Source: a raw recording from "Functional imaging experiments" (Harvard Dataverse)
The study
Two-photon imaging of one mushroom body output neuron type per fly (MBON03, MBON04 or MBON22) in 27 tethered flies, single- or group-housed (inferred from file labels). Each has five 5-minute trials: alone (control), before, during, and 1 h and 2 h after a second fly enters.

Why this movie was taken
It is trial 4 of 5 for one fly labelled group-housed, 1 h after a second fly entered, still together. The adult female Drosophila is head-fixed on an air-supported ball. MBON04 (beta'2mp-bilateral) neurites express GCaMP6s and tdTomato. Same single-plane field in three panels: top, green, GCaMP6s (calcium); middle, GCaMP6s dF/F, black (0 or less) to pale yellow (2 or more), F0 being each pixel's 20th percentile, with dim pixels damped; bottom, magenta, tdTomato, calcium-insensitive. 300 frames, 1.00 s apart, 0 to 300.6 s from scan start, each the mean of 8 raw frames; 0.311 µm/pixel; orientation unknown. Aligned on tdTomato and smoothed; edges filled by reflection. Drift, deformation and bleaching are uncorrected, so changes shared with tdTomato may not be calcium. The authors excluded the first minute because scan onset appeared to affect fluorescence. No timed stimulus; walking and encounters are not shown.

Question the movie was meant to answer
Does calcium in MBON04 neurites change over this trial, when and where, and does tdTomato change too?

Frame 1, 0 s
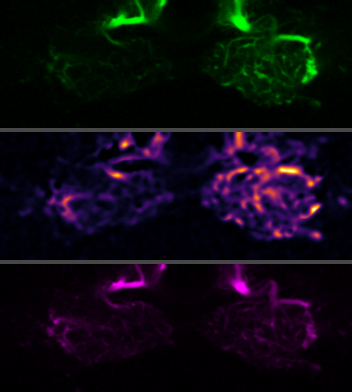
MBON04 is one of the output neurons that carry the mushroom body's verdict to the rest of the brain. In other work it is glutamatergic: its sparse dendrites in β'2mp lie among Kenyon cell outputs, and a single cell sends dense axons to both hemispheres (PMC4273437). Dopamine neurons adjust the weight of that input, and activating a set of output neurons that includes it promotes avoidance and wakefulness (PMC4273436). Spikes and synaptic input let calcium in and brighten GCaMP6s, with decay over a second or more, so brief bursts blur together here.

Two fine neurite arbors flank the midline, each near thick processes; this field alone cannot tell dendrite from axon. At scan start both arbors are probably above their resting calcium: GCaMP6s is about 40% above its trial median on each side. The much brighter arbor is not necessarily more active. It holds about five times the GCaMP6s of the other with only 1.4 times the tdTomato, and a similar imbalance is present when this fly is alone, so unequal GCaMP6s expression or resting level is likelier. Its partner's dF/F looks weaker partly because dim neurites are damped. Scan onset, unbleached fluorophore and movement could all add to this start. The thickest processes show little dF/F, perhaps because their signal is near saturation.

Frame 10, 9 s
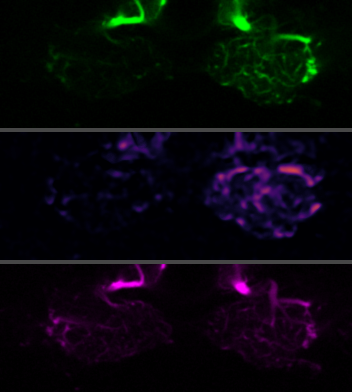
MBON04 fluorescence settles quickly from its scan-onset level in both arbors, proportionally more in the fainter one. GCaMP6s falls by about 17% in the brighter arbor and 32% in the fainter one, while tdTomato falls by only 8–9%. Bleaching therefore cannot explain all of the decline, and calcium is probably dropping too. The same opening fall occurs when this fly is alone, which points to the scan-onset effect the authors excluded, or a response to it, rather than to company. Waning Kenyon cell drive could look similar.

The brain also moves. At 7–8 s the brighter arbor's upper neurite nearly regains its first dF/F and its segments sharpen while the gaps darken, and tdTomato changes with it: the upper neurite strengthens and the vertical neurite's lower part and side branches weaken. By 9 s both have largely reversed. That bump is probably a displacement of the neurites through the plane, not a second burst. The broad, diffuse elevation present among the branches at 4 s has no such tdTomato match and is the better sign of raised calcium.

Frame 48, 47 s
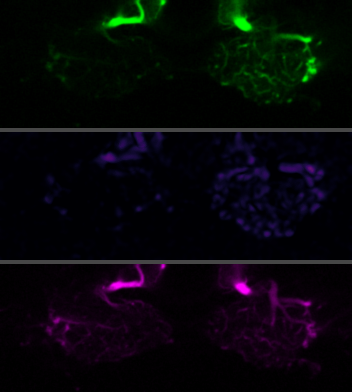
MBON04 calcium continues down to a low level here, and the peaks on the way are probably brain movement. The upper neurite, inner branch, outer edge and thick processes flare together at 13, 19, 27–28, 36 and 43 s, with many fine branches dark between them. Each time tdTomato shows a new cross-section: the upper neurite strengthens, the inner branch appears and the vertical neurite fades. The flares share one pattern and come 6–9 s apart, as they would if the brain were repeatedly pushed to the same position and released. A rhythmic muscle or gut movement could do that, but the body is not shown. Burst after burst of Kenyon cell input would not readily darken neighbouring branches each time.

Between displacements dF/F is low, at 15, 34 and 47 s, and the fainter arbor stays close to baseline apart from a slight swell near 24–28 s, which could be weak calcium or the altered position. The faint, even dF/F across the brighter arbor's fine branches at 47 s is probably that arbor at rest in its usual plane, with weak tonic input possible.

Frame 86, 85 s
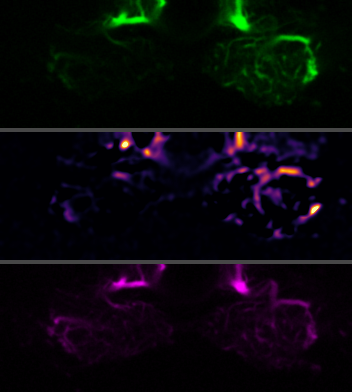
MBON04 calcium stays near its lowest level of the trial so far, while the brain keeps swinging its neurites through the plane. The upper neurite, curved inner branch, outer edge and thick processes on both sides rise together at 52, 58, 68, 76 and 85 s. At 52, 68 and 85 s a faint band also links the thick processes. tdTomato redraws the same anatomy at each swing: the vertical neurite fades, the outer edge becomes more continuous and the thick processes change shape. GCaMP6s meanwhile dims in many other fine branches, so different neurites have entered the plane.

The swings remain 6–10 s apart, so this is a recurring displacement and not a quiet spell broken at the end. In between, at 66 and 79 s, the brighter arbor keeps only a low dF/F in fine branches or scattered spots. The fainter arbor hardly departs from baseline apart from a small swell at 74–78 s. When frames with similar tdTomato anatomy are compared, GCaMP6s gains nothing extra at 85 s, so no hidden burst needs to be assumed. Fly movement could cause the swings, but if so it brings little MBON04 calcium with it.

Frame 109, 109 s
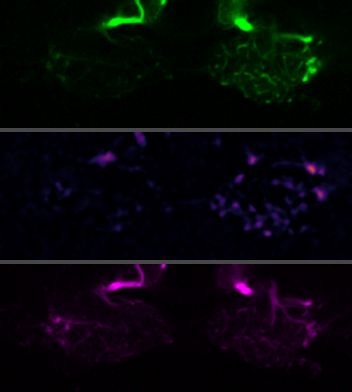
MBON04 shows a weak candidate calcium rise, clearest in the fainter arbor, among further swings of the brain. Between 88 and 90 s the fainter arbor's GCaMP6s climbs by about a quarter or more and its outer loop and fine branches gain dF/F, while its tdTomato barely changes. It stays roughly 20% above what the same tdTomato position usually gives at 91 and 93 s and about 15% above at 97–98 s, then subsides by 100–101 s. The brighter arbor has a faint, branch-wide haze at 93 and 98 s, but its gain for the same position is only a few per cent. The rise is therefore lopsided: weak input spread to both sides is plausible, though local calcium or slight deformation on one side could also explain it.

The familiar displacement set (upper neurite, inner branch, outer edge and thick processes) recurs at 90, 96–97 and 105–106 s, still several seconds apart, and fades between. At 109 s a nearly complementary set is raised: the upper neurite's tip, beads along the outer edge and fine lower branches, as tdTomato brings the vertical neurite and its side branches into view. The arbors have probably passed to the other side of their usual plane.

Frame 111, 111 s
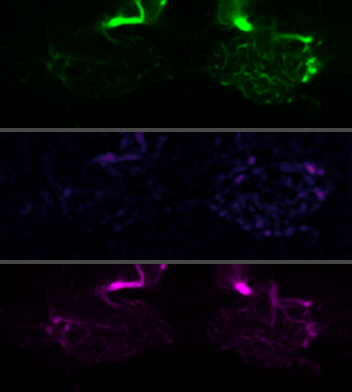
MBON04 settles toward its low state over these two seconds without a burst. In the brighter arbor, the raised beads at the upper neurite's tip, outer edge and lower branches lose dF/F steadily through 110 s. By 111 s only the tip and one outer-edge bead stand out, while many branches that were dark at 109 s have gained a faint, nearly even dF/F.

That mix of falling beads and filling gaps is probably the arbor easing back after a small displacement, since calcium clearance alone would not raise the dark segments. The tdTomato vertical neurite and its side branches barely change, however, so the shift must be slight, and some fading could be GCaMP6s decay after local calcium entry. The faint, branch-wide level resembles that near 66 s, between two displacements, and could be weak tonic Kenyon cell drive or simply the arbor's usual position in the plane. The fainter arbor stays low.

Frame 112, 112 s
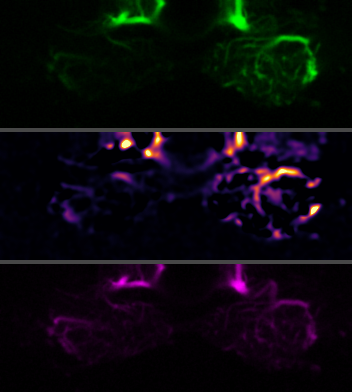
MBON04's neurites are abruptly displaced within this one second, so the strongest dF/F in the brighter arbor since the first half-minute is probably brain movement rather than a calcium burst. The upper neurite, curved inner branch, outer edge and thick processes on both sides jump together, largely the set raised at 85 s, and the jump comes about 6 s after the last one, in keeping with the recurring swings. tdTomato redraws the same anatomy: the vertical neurite mostly fades, leaving a hooked upper part, the upper neurite becomes a continuous arc into the inner branch, and the thick processes change shape. A process entering pixels that are usually dim raises dF/F without any calcium entry.

Many fine branches that shared the faint, even level at 111 s go dark, which a common Kenyon cell drive would not readily explain. The fainter arbor's few raised segments also coincide with tdTomato changes, and its total GCaMP6s hardly changes. A weak band now links the thick processes across the midline, perhaps a commissural neurite brought nearer focus. Some real calcium could still be hidden within the displacement.

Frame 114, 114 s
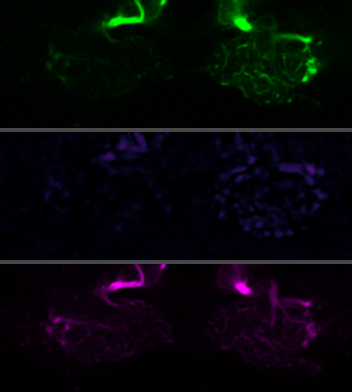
MBON04's arbors slip back to their usual place in the plane within about two seconds, and little calcium seems to have been hidden in the 112 s jump. At 113 s the upper neurite, inner branch, outer edge and thick processes keep the same pattern at roughly half strength or less. By 114 s that pattern has gone, apart from a weak rise toward the upper neurite's tip. tdTomato reverses in step: the vertical neurite and its side branches return, the continuous arc breaks up and the thick processes regain their shape. The 113 s picture could therefore blend both positions.

GCaMP6s decay alone would not refill the fine branches that went dark, yet they regain a faint, even dF/F resembling that at 111 s. A strong arbor-wide calcium rise should probably have left some residue there, though a small, brief one could have cleared. The midline band fades with the displacement, and the fainter arbor stays low.

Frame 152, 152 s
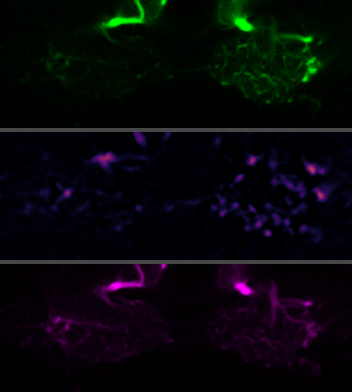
MBON04 shows its best candidate yet for a calcium rise in both arbors, at 144–150 s, amid the recurring swings. The familiar displacement set (upper neurite, inner branch, outer edge and thick processes) rises while many fine branches go dark at 119, 128, 134, 140 and 147 s. Between these swings, as at 127 and 139 s, both arbors are low.

By 144 s a diffuse dF/F fills the brighter arbor, including its gaps, and spreads through the fainter one. GCaMP6s is then about 15% and 25% above what the same tdTomato anatomy usually gives. The excess lasts through 148 s although the arbors meanwhile pass to the offset position and then swing to the opposite one. A rise that survives these changes of plane is hard to blame on focus, so shared input probably drives it, and its fading by 151–152 s suits calcium clearance. MBON04 axons reach both hemispheres, so spikes from even one cell might do this.

At 152 s the arbors are offset again: the upper neurite's tip, outer edge and lower beads stand out, partly matching the 109 s set, with little excess calcium. A thin neurite toward the midline becomes visible in GCaMP6s, perhaps a commissural branch.

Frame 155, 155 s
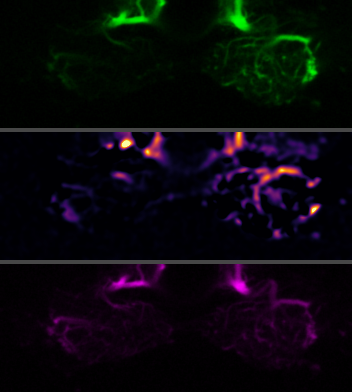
MBON04's arbors are probably displaced again within one second at 155 s, after a quiet spell with no sign of calcium building. From 152 to 153 s the brighter arbor's beads, the upper neurite's tip and the thick processes lose some dF/F, then hold much the same pattern at 154 s while tdTomato barely changes. That plateau suits a small, sustained offset, though weak residual calcium could contribute.

At 155 s the upper neurite, curved inner branch, outer edge and thick processes jump together, closely matching the 112 s set, while many lower branches go dark. tdTomato shows why: the lower vertical neurite and its side branches fade, the inner branch appears, and a shaft enters above the thick process beside this arbor. The fainter arbor's weak rises also follow a reshaped outer loop in tdTomato. GCaMP6s brightens more than tdTomato in the upper neurite, so added calcium there remains possible, but shared Kenyon cell drive would not readily darken neighbouring branches.

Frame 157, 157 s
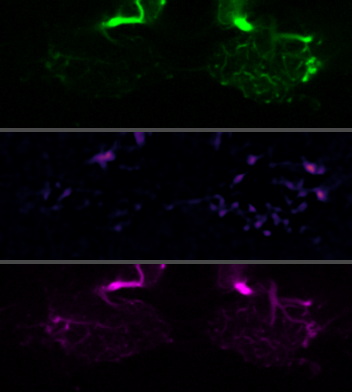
MBON04's arbors swing back through the imaging plane over two seconds, without the arbor-wide glow a burst would probably leave. At 156 s the upper neurite, inner branch and thick processes keep the 155 s pattern, but their dF/F is much weaker. tdTomato is part-way back, with the vertical neurite returning while the upper neurite stays in view, so this frame probably catches an intermediate position. GCaMP6s decay after a small calcium rise could add to the fall, as the upper neurite's dF/F drops while its tdTomato changes little.

By 157 s a different set is faintly raised: the upper neurite's tip, an outer-edge bead and many lower branches that were dark at 155 s. tdTomato shows the vertical neurite and its side branches strongly again. This resembles 109 and 152 s, so the arbor has probably passed to the other side of its usual position. The thin neurite toward the midline reappears too, supporting a real process, perhaps commissural, seen only at this depth. The fainter arbor shows only weak spots.

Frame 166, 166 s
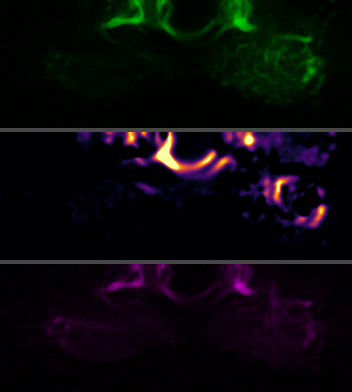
MBON04's arbors undergo their largest displacement yet at 166 s, and the intense dF/F there is probably a neurite entering the plane rather than a calcium burst. A curved process now joins the thick processes across the midline in both GCaMP6s and tdTomato. This supports the commissural neurite guessed at 112 s and suits a neuron type known to be bilateral, though this plane cannot trace which cell it belongs to. Both arbors and the thick processes dim and blur in both markers, while the vertical neurite persists faintly, so this averaged second probably mixes positions. The inner branch and outer edge also reach high dF/F, and any calcium there is hidden.

Earlier, a smaller shift at 160 s raises the upper neurite and outer edge. At 161 s a faint, branch-wide dF/F covers both arbors without clear tdTomato brightening, then weakens by 165 s. Like 146 s, this could be brief shared Kenyon cell drive, perhaps accompanying movement, but passing through another focal position would look similar.

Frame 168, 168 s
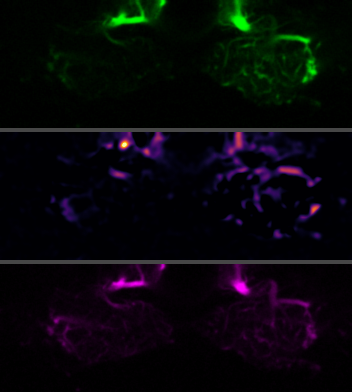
MBON04's arbors are carried further through the imaging plane at 167 s, the peak of this displacement, and then return most of the way within a second. At 167 s the neurite crossing the midline becomes one continuous arch between the thick processes in both markers. The brighter arbor also shows a new cross-section, its upper neurite curving into several radiating inner branches as the vertical neurite drops out. These are crisp in tdTomato, which supports reading the blurred 166 s frame as a mixture of positions.

By 168 s the arch's near-maximal dF/F has fallen to a trace while its tdTomato disappears, so it left focus rather than merely clearing calcium. The thick processes and the hooked vertical neurite return in tdTomato. Patchy rises remain in the upper neurite, inner branches and outer edges of both arbors, with dark gaps between. A small residual offset probably explains most of this, though weak calcium after the movement remains possible.

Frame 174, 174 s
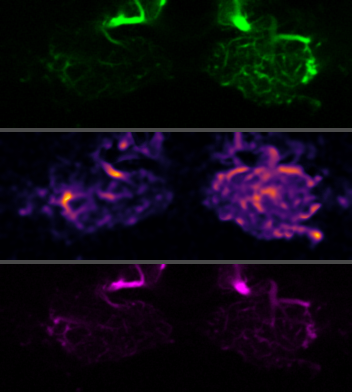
MBON04 now shows the clearest calcium rise of the trial, probably a sustained burst reaching both arbors. Between 172 and 174 s, GCaMP6s brightens in fine branches across the brighter arbor, and dF/F spreads from a few segments to nearly the whole arbor. The fainter arbor rises at the same time, most strongly in its inner neurite and outer branches. GCaMP6s climbs by about 38% and 55% on the two sides while tdTomato rises by only 6% and 2%, and it is 30–60% above other moments with almost identical tdTomato anatomy, so focus cannot explain it. Branches rise together instead of swapping. Shared Kenyon cell drive to both sides could do this, but so could spikes in a single MBON04, whose axon is known to supply both hemispheres (PMC4273437). The thick processes change less, perhaps because their signal is near saturation.

Before this, the arbors were displaced again at 170 s, when the midline arch returned in both markers. The arch had gone by 171 s, leaving a mild displacement with low dF/F outside the familiar segments. The rise starts about three seconds after the 170 s displacement. Fly movement could be linked to it, but most earlier displacements had no such sequel. This makes real calcium more plausible for the two-sided rise at 144–150 s.

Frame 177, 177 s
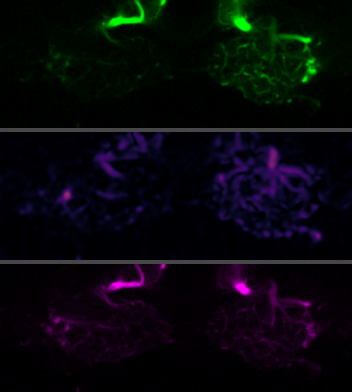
MBON04's calcium rise now decays in both arbors together, as expected if a shared burst ended around 174 s and the neurites then cleared their calcium. dF/F falls modestly by 175 s, more steeply by 176 s, and most of the rise has gone by 177 s, although both arbors stay roughly 10% above the level usual for this position. The fainter arbor follows the same course, keeping weak signal in its inner neurite and one outer spot. Branches fade in place instead of swapping, and the tdTomato arbors stay similarly bright, so loss of focus cannot readily explain the fall. A decay over a few seconds suits GCaMP6s unbinding and calcium extrusion, perhaps with input tapering off; this strengthens the case for real activity at 174 s.

The vertical neurite peaks about a second later, at 175 s, and keeps its dF/F longest. Its GCaMP6s rises some 14% from 174 to 175 s while its tdTomato gains about 5%, so a small shift contributes but does not account for all of the lag. A thicker neurite may fill and clear more slowly than fine branches, or it may belong to another labelled cell.

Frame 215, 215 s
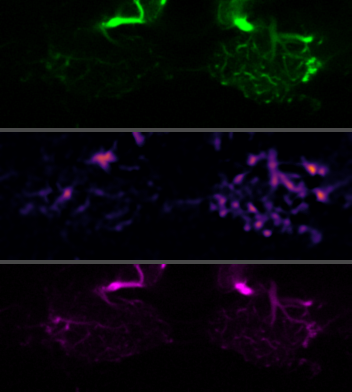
MBON04 has at least two sustained calcium rises in both arbors here, at 185–190 and 206–214 s, with shorter ones at 182 and 202 s. At 185–190 s dF/F spreads through fine branches on both sides. GCaMP6s runs 15–20% above the level usual for the same tdTomato anatomy in the brighter arbor and 20–45% above it in the fainter one, through positions on both sides of the usual plane. It is down by 191–192 s. A one-second peak at 202 s fades over two to three seconds. Then from 206 s a haze fills the brighter arbor's gaps again, the fainter arbor's outer spot and inner neurite brighten, and at 211 s the excess is about 25% and 50%, close to the 174 s event, before falling by 215 s. Shared input to both sides, or spikes in an MBON04 cell that projects to both, probably recurs for several seconds at a time.

Movement reshapes these rises without making them. At 185, 189 and 209 s the arbors swing toward the upper neurite and inner branch and dark gaps open. At 196 and 215 s they sit on the opposite side, with beads, the upper neurite's tip and the thin midline neurite raised. The vertical neurite again outlasts the fine branches, still high at 211–213 s.

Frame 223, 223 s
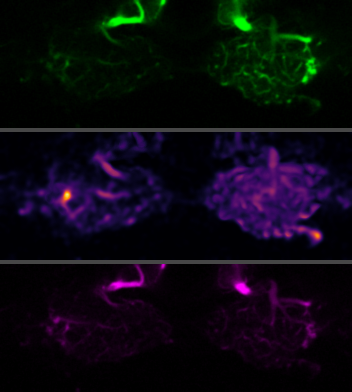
MBON04 now begins another strong calcium rise in both arbors, comparable to those at 174 and 211 s. The arbors first hold the offset position through 218 s, with the same beads raised and GCaMP6s back at the level usual for that position, then slip back by 219 s to low, even dF/F. At 220 s the upper neurite brightens, suggesting a slight shift the other way. By 222 s dF/F spreads through nearly all the brighter arbor's fine branches and much of the fainter arbor, and it is slightly higher at 223 s. Over those seconds GCaMP6s climbs by roughly 20% in the brighter arbor and 40% or more in the fainter one.

tdTomato gains only a few per cent, so shared input, or spikes reaching both sides, is likely. Between 222 and 223 s the upper neurite eases while the vertical neurite gains, so some movement is mixed in, and the filled gaps may include out-of-focus neurites. The strongest rises are an outer spot in the fainter arbor and a lower outer process of the brighter one, which also stood out at 174, 188 and 211 s. Faint baseline signal there could exaggerate them, but their return with each broad rise suggests they share the same activity.

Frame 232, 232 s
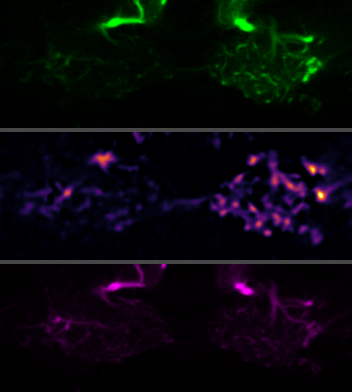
MBON04's two-sided calcium rise peaks at 224–225 s and then decays, before its arbors slide into the offset position again. At 225 s dF/F is raised across the brighter arbor's fine branches, upper neurite and inner branches, while the fainter arbor is also high and tdTomato hardly changes. Both arbors then fade by 227 s, with the brighter arbor's haze thinning between branches. The vertical neurite peaks about a second later, at 226 s, with steady tdTomato, as it did after 174 s. The upper neurite's dip at 226 s and partial return at 227 s show some movement too.

From 229 s the familiar beads and midline neurite return, and by 232 s the beads at the upper neurite's tip and outer edge are near maximal while the gaps go dark. tdTomato shows the vertical neurite's side branches strengthening, the upper neurite thinning and the thick processes changing shape, so a displacement deeper than at 215 s makes this pattern. Calcium is probably still raised underneath it: through 229–230 s GCaMP6s pauses in its fall on both sides, perhaps renewed input, and is then still falling at 232 s while the position stays similar.

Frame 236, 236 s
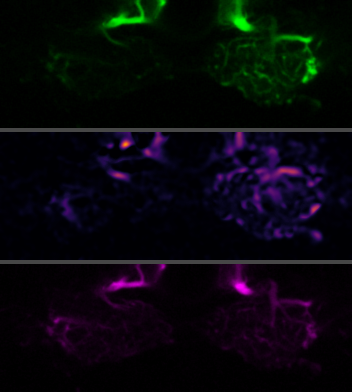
MBON04's calcium finishes decaying while its arbors stay parked in the offset position for three more seconds, then swing back within one second. From 232 to 235 s the beads, midline neurite and outer-edge spots keep almost the same dF/F while tdTomato holds its shape, which supports a held displacement of the brain, perhaps a sustained change in posture. Underneath that fixed pattern, total GCaMP6s still falls, by about 10% in the fainter arbor and 5% in the brighter one, while tdTomato falls by 1% or less. With position nearly constant, this is probably the tail of the 222–230 s calcium rise being cleared. The beads themselves do not follow it, so they mainly report position.

At 236 s the beads and midline neurite vanish, and the upper neurite and many previously dark fine branches rise weakly. tdTomato changes with them: the vertical neurite thins, the upper neurite lengthens, the fainter arbor's outer loop reshapes, and the shaft above the thick process returns, as at 155 s. The arbors have therefore probably passed slightly beyond their usual plane. The brighter arbor's diffuse rise could include weak input, but a blend of positions within this second would look similar, and the fainter arbor shows only a patch at its reshaped loop.

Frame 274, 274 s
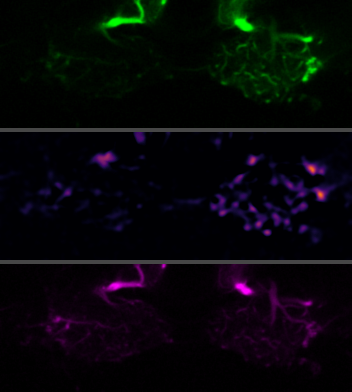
MBON04 shows no clear calcium burst here; its arbors rest in the offset position and are briefly swung out of it about every seven seconds. They are back in it by 239–240 s, with the upper-neurite tip, outer-edge spot, lower beads and midline neurite raised and the gaps dark. tdTomato shows the thick vertical neurite with its diverging side branches. At 244, 251, 265 and 271 s, and partly at 258 s, the beads vanish for a second or two, while the upper neurite, inner branch and thick processes rise and tdTomato changes to match. The 236 s swing was therefore one of a series, much like the swings early in the trial but starting from a more offset rest position. A rhythmic muscle or gut movement superimposed on a held posture would fit, though the body is not shown.

Both arbors' total GCaMP6s stays within several per cent of one level throughout, and the fainter arbor gains almost nothing during the swings. Calcium from one burst should not freeze into the bead pattern for so long. At 268 s the beads weaken together, soon after the 265 s swing, and recover by 274 s; incomplete return to the offset position fits best.

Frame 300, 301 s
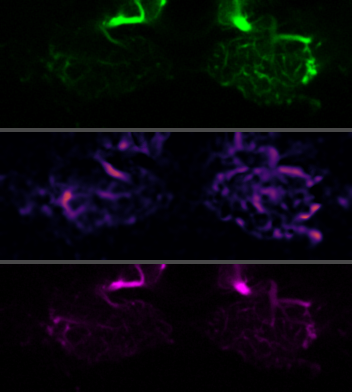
MBON04 ends the trial with a probable calcium rise, clearest in the fainter arbor, as its arbors swing out of the offset position once more. The familiar beads and midline neurite are present at 274, 284, 288 and 297 s but weaken at 278, 285 and 292 s as gaps fill faintly, still about seven seconds apart. Their near-identical return suggests the same recurring partial displacement of the brain, with no extra calcium.

From 300 to 301 s the beads go and dF/F rises through most branches of both arbors, well above 278 or 292 s. tdTomato shows real movement: the vertical neurite's diverging side branches fade and the fainter arbor's inner neurite sharpens. Yet compared with recent moments of almost the same tdTomato anatomy, at 245, 252, 266 and 272 s, the fainter arbor's GCaMP6s is about 30% higher and the brighter arbor's only 5–8% higher. Position therefore explains most of the brighter arbor's new pattern, while calcium probably explains the fainter arbor's rise and a little of its partner's. The fainter arbor's outer spot and the brighter arbor's lower outer process stand out as in the earlier broad rises. Recording stops before any decay could test this.

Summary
MBON04 carries mushroom body output. In other work it has sparse dendrites in β'2mp and sends dense axons to both hemispheres (PMC4273437), and activating a set of output neurons that includes it promotes avoidance and wakefulness (PMC4273436). Here two processes overlap. First, the brain swings the arbors through the plane, roughly every 6–9 s for most of the trial and most strongly at 166–167 s, when a midline arch appears; from about 229 s the arbors rest in an offset position with brief swings out of it. Second, GCaMP6s probably reports spells of calcium entry shared by both arbors. After scan onset both arbors settle within about 10 s and stay low. A lopsided weak rise occurs at 89–98 s and a two-sided one at 144–150 s. Strong two-sided rises then cluster in about a minute: 173–176, 185–190, 206–214 and 222–226 s, the last with a tail to about 235 s, with shorter ones at 182 and 202 s. Calcium then stays low until a rise in the last two seconds, mainly in the fainter arbor.

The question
Yes, MBON04 calcium probably changes. At the peaks of the four strong rises GCaMP6s is about 20–35% (brighter arbor) and 45–60% (fainter arbor) above what the same tdTomato anatomy gives at other times. tdTomato also changes: it dims by about 30% over the trial, and its anatomy shifts at every swing, including 28, 85, 112, 155, 166–167, 170 and 232 s. dF/F peaks in the upper neurite, beads and arch at those times mainly report position. The rise at 301 s partly shares a position with earlier frames, but the fainter arbor gains about 30% over recent frames in that position. The high start also occurs when this fly is alone, so scan onset is its likeliest cause. One plane of one fly, without walking or encounter records, cannot link any of this to company.

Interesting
The two arbors differ about fivefold in GCaMP6s but 1.4-fold in tdTomato, and a similar imbalance is present in the alone and 2 h trials. Yet they rise together, the fainter one proportionally more. Unequal GCaMP6s expression, or higher resting calcium that leaves one side less room to brighten, could explain both. Antibody staining for GCaMP6s and calcium saturation would separate them. One MBON04 projecting to both sides could synchronise them; single-cell labelling would test this.

The vertical neurite's GCaMP6s peaks about a second after the fine branches at 175 and 226 s, and outlasts them near 211 s, while its tdTomato changes much less. It may be a shaft that fills and clears slowly, or belong to another labelled cell. I have moderate confidence. Faster volumetric imaging could test this.

The swings look rhythmic, and averaged over 14 of them between 62 and 162 s calcium hardly changes in the following seconds. That argues against displacement itself as the usual trigger, although the strong cluster of rises follows the largest displacements at 166–170 s. Their source, perhaps a rhythmic muscle or gut movement, is not shown. Video of the body and proboscis with motion-corrected volumes would identify it.

